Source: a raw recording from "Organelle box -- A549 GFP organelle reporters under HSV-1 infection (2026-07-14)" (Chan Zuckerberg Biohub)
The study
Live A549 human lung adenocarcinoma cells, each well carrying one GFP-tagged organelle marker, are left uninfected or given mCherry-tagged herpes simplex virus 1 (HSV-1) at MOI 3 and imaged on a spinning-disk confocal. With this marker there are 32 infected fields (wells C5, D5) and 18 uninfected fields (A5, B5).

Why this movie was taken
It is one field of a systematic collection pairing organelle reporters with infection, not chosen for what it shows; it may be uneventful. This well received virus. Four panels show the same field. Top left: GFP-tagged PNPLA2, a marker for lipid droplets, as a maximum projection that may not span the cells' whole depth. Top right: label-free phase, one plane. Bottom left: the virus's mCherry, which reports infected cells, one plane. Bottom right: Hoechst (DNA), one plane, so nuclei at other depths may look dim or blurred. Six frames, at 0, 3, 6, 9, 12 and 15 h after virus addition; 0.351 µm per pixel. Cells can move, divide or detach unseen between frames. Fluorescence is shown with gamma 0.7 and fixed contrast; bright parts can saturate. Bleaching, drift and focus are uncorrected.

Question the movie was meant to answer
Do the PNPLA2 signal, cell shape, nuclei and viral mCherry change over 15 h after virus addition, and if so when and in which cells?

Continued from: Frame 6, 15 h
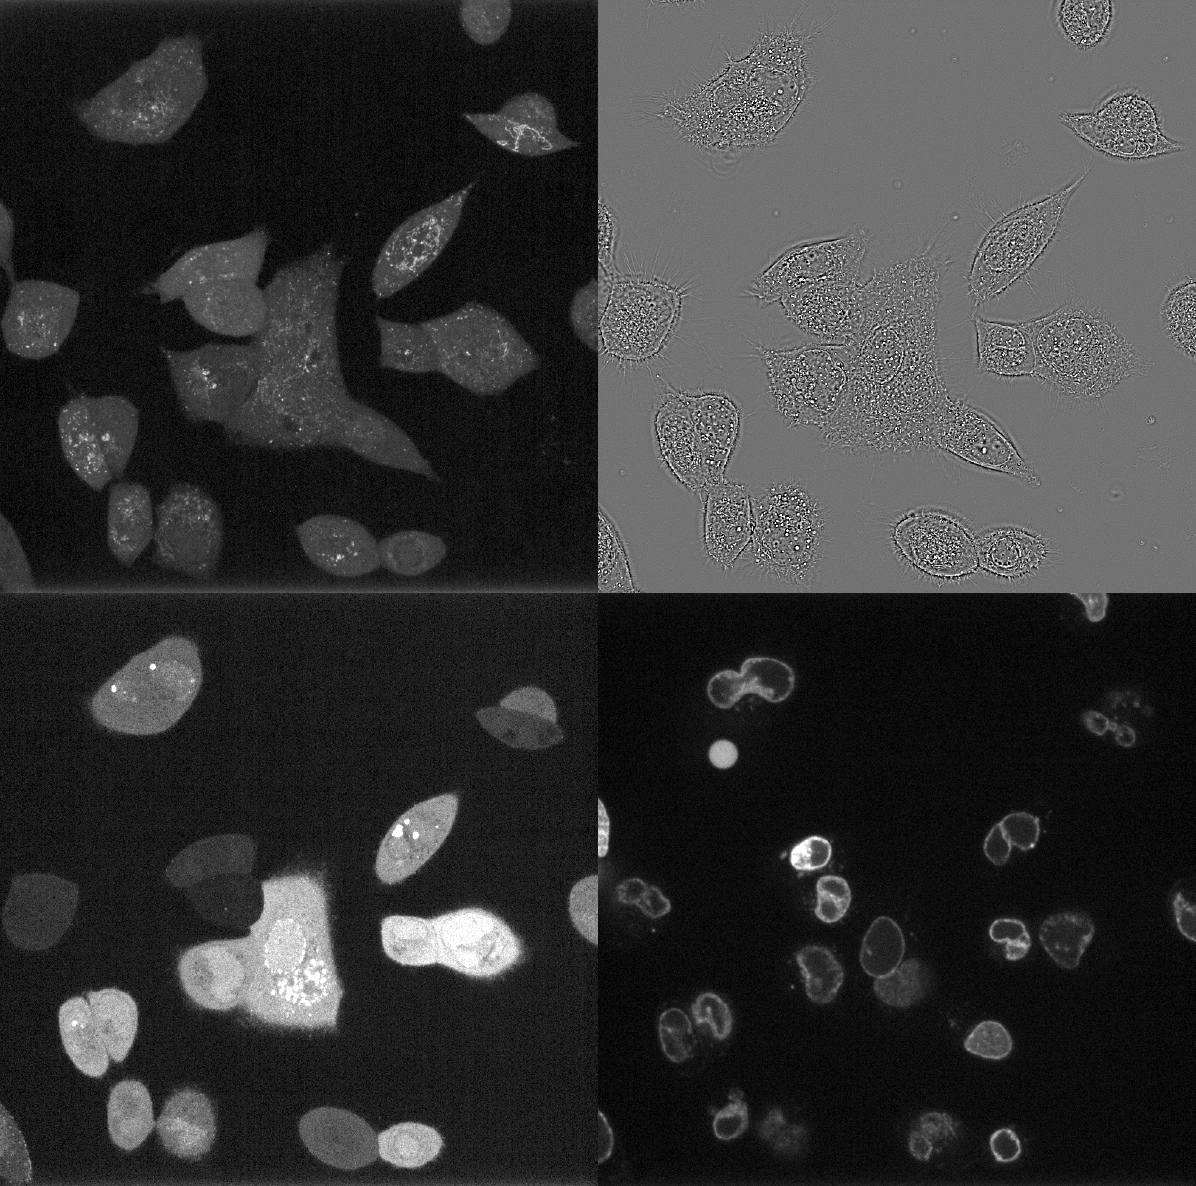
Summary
A549 cells keep neutral lipid in droplets, and the lipase PNPLA2 sits on their surface. HSV-1 replicates in the nucleus and redirects host transcription and membranes. At 0 h the cells were mostly spread, with many PNPLA2 puncta, mostly filled nuclei and no mCherry. By 3 h many had contracted and some nuclei were indented, still without mCherry. At 6 h mCherry appeared in a minority of cells, and some nuclei had Hoechst signal at the rim around a dim interior, probably because replication compartments displaced chromatin; one cell had probably divided unseen into a round pair. By 9 h most cells were positive at different levels, two formerly separate cells had apparently fused, and PNPLA2 traced branching threads in two cells. At 12 h mCherry was stronger and formed large bodies in some cells. The large spread cell contracted at 12 h and turned positive by 15 h, when both strongly diffuse cells were also weakly positive. A triangular cell stayed negative with a filled nucleus. Most cells remained attached.

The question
Largely answered. mCherry clearly changes: it is absent at 0 and 3 h, present in a minority at 6 h, and present in most cells by 9–15 h. Shape and nuclei also change: the area covered by cells falls about 18% by 3 h and 37% by 15 h, and nuclei turn rim-bright and lobed from 6 h. Both can precede detectable mCherry, as the large spread cell shows between 9 and 15 h, and some contracted cells re-extend. In two uninfected fields the cells instead spread over 15 h and kept filled nuclei, while three other infected fields contracted by about 40%, so these changes go with infection; the 3 h contraction is less secure because it was weaker in those fields. PNPLA2 puncta thin by about half over 15 h, but equally so in the uninfected fields, so their decline is not evidence of a viral effect; bleaching and focus could contribute. Threads appeared in all four infected fields examined and in neither uninfected one, although they do not follow mCherry level. These are few fields, not independent replicates.

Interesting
1. PNPLA2 threads form and dissolve in turn. They appear in the upper and large cells at 9 h, in one of the strongly diffuse pair at 12 h when its mCherry is barely detectable, and in the lone cell and one of the upper pair at 15 h. Lipase may move onto ER, or droplets may align on microtubules. The pattern is clear; its identity is uncertain. Image often with lipid dye, ER and tubulin markers, with and without nocodazole and virus.

2. Two cells separate at 3 h became one by 9 h, sharing mCherry, yet their nuclei differ through 15 h: the one from the elongated cell is rim-bright, the other more filled. Sharing cytoplasm may not start replication in the second nucleus. Fusion is well supported; the nuclear difference is less so, because the second nucleus may be out of plane. Test with faster imaging, z-stacks and ICP8 staining.

3. The triangular cell stays negative while touching this strongly positive cell. It may have escaped virus (about 5% expected at MOI 3), or resist or delay expression; confidence is moderate. Test with viral-genome FISH, ICP4 staining and longer imaging.

